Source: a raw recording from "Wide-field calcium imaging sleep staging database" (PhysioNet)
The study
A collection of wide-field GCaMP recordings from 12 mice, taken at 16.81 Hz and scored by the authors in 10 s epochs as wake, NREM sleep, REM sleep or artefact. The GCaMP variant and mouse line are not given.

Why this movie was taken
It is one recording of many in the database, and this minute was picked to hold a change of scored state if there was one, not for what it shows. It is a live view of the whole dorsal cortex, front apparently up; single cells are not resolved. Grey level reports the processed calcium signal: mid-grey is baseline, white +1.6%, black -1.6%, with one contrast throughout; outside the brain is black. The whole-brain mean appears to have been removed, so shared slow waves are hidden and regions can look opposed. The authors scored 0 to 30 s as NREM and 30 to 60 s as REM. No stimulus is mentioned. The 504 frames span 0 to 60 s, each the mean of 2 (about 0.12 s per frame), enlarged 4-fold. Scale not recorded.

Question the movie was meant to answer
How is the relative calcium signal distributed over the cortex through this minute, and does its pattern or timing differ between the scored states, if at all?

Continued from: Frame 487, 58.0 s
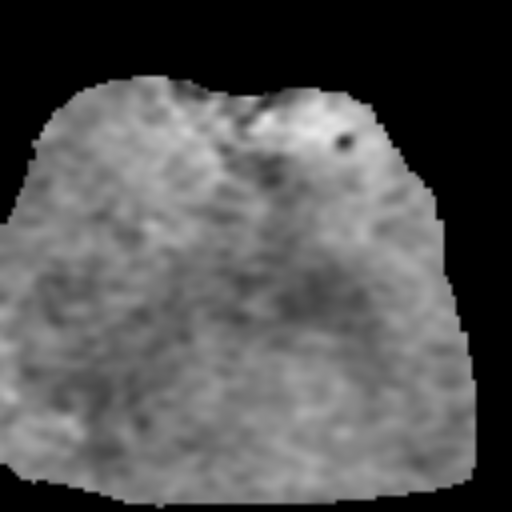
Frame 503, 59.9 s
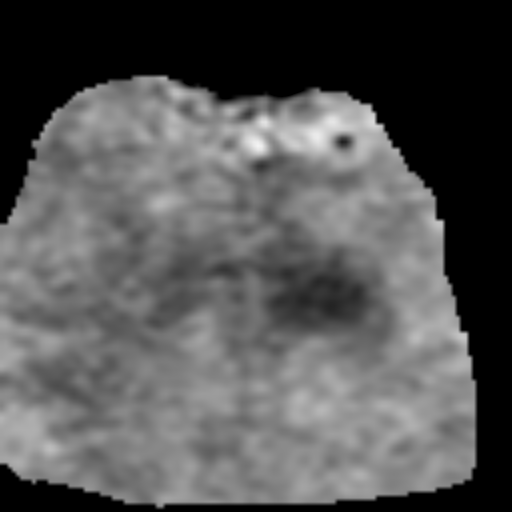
Sensorimotor cortex keeps its weakened layout to the end, with brief swings but no sustained return of the opposition. The right parietal core appears deeper at 58.8 s, shallower near 59.0 s and deeper again at 59.4 s, and the left medial trough appears and nearly vanishes with it. These paired swings last only a frame or two; averaged over half a second, the right core stays between about -0.85 and -1.1% and the left lateral trough becomes slightly shallower. The overall contrast remains among the lowest of scored REM. Coordinated neural fluctuation is possible, but changes this brief also allow pulsation or recording noise.

Posterior cortex stays slightly above the mean and swings opposite to the troughs, so mean removal may shape both. Motor cortex away from the midline is now modestly high on both sides. The right frontal pole stays high throughout, which weakens momentary motion as its cause, but edge or vascular signal remains possible.

The minute thus ends with a weak, right-dominant layout much like the one at its start in NREM. The strong posterior activation appeared in REM, but it did not last through it, and one transition cannot establish that it is state-specific.

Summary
Cortical areas in both hemispheres share thalamic and callosal input, so their activity tends to rise and fall in matching territories. GCaMP reports the calcium of many active neurons at each point, here relative to the whole-brain mean. In scored NREM (0 to 30 s), medial somatosensory-parietal cortex was repeatedly quieter than the rest, usually more on the right, in slow phases of several seconds that reached motor cortex at 15 to 16 and 23 to 25 s. Rapid paired swings rode on these phases throughout the minute. Right posterolateral cortex was locally active at 12.8 to 14.5 s, and medial frontal cortex rose late in NREM. The layout continued across 30 s. In scored REM, posterior cortex, probably retrosplenial and visual, rose strongly at 31 to 36 s and, mainly on the right, at 42.5 to 50 s, with deeper sensorimotor troughs. Between these, at 36 to 42 s, medial frontal and motor cortex rose while posterior cortex fell. Opposition weakened after 49 s and stayed weak from about 56 s to the end.

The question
The movie answers this partly. Relative activity is distributed as paired sensorimotor troughs, usually right-dominant, against higher posterior and sometimes medial frontal cortex. This layout appears in both states (23.1 and 33.9 s), with weak contrast also in both (0.0 and 59.9 s). REM differed mainly in strength: right visual cortex averaged +0.6% against +0.15% in NREM, and the left lateral trough -0.95% against -0.6%. No switch occurred at 30 s; the posterior rise began near 30.4 s and was strong from 31.3 s. Another NREM-to-REM recording of this mouse and one of a second mouse also showed rising posterior and falling sensorimotor signal in scored REM, the second more gradually, in line with other mouse work (PMC9653484). Timing differs less clearly. Fast sensorimotor swings occurred in both states without a clear delta rhythm. Their 2 to 3 Hz power roughly halved in REM in the left sensorimotor cortex, but this was not repeated in the mouse's other transition. Right visual cortex fluctuated strongly at 0.5 to 2 Hz only until about 15 s, losing this well before the score changed. Mean removal hides shared slow waves, the display floor cuts off the deepest troughs, and so few transitions cannot establish state dependence.

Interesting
1. The right parietal core stayed low through most of both states (0.0, 46.0, 59.9 s). A similar pair of troughs appears in the mouse's other NREM-to-REM recording, but not as a standing pattern in a recording of mostly wake. It could reflect a local circuit difference in sleep, or vessels, preparation or how baseline was set. I am confident it recurs, but not of its cause. Compare more sessions and mice, with haemodynamic correction and electrodes on both sides.

2. Frontal-motor and posterior cortex exchanged activity in near-perfect opposition at 40 to 44 s, while the sensorimotor troughs persisted. Medial frontal cortex had also been about +0.55% at 28 to 30 s, so its activity is not peculiar to REM. Alternating drives to motor and visual-retrosplenial networks are possible, but mean removal alone could mirror one change in the other. I am confident of the opposition, less of the mechanism. Reanalyse without mean removal across many REM bouts, with acetylcholine imaging.

3. Sensorimotor cortex on both sides swung together from one 0.12 s frame to the next, with posterior cortex opposite (9.7 to 10.3, 35.8 s). The swings carry almost nothing over from frame to frame, although GCaMP6 needs at least about 0.14 s to lose half its signal (PMC4177405). Another recording of this mouse shows much smoother changes. Shared noise, pulsation or imperfect correction may therefore add to any down states or local REM slow waves. My confidence is moderate. Raw fluorescence and reflectance at full rate, with laminar recordings, would separate them.

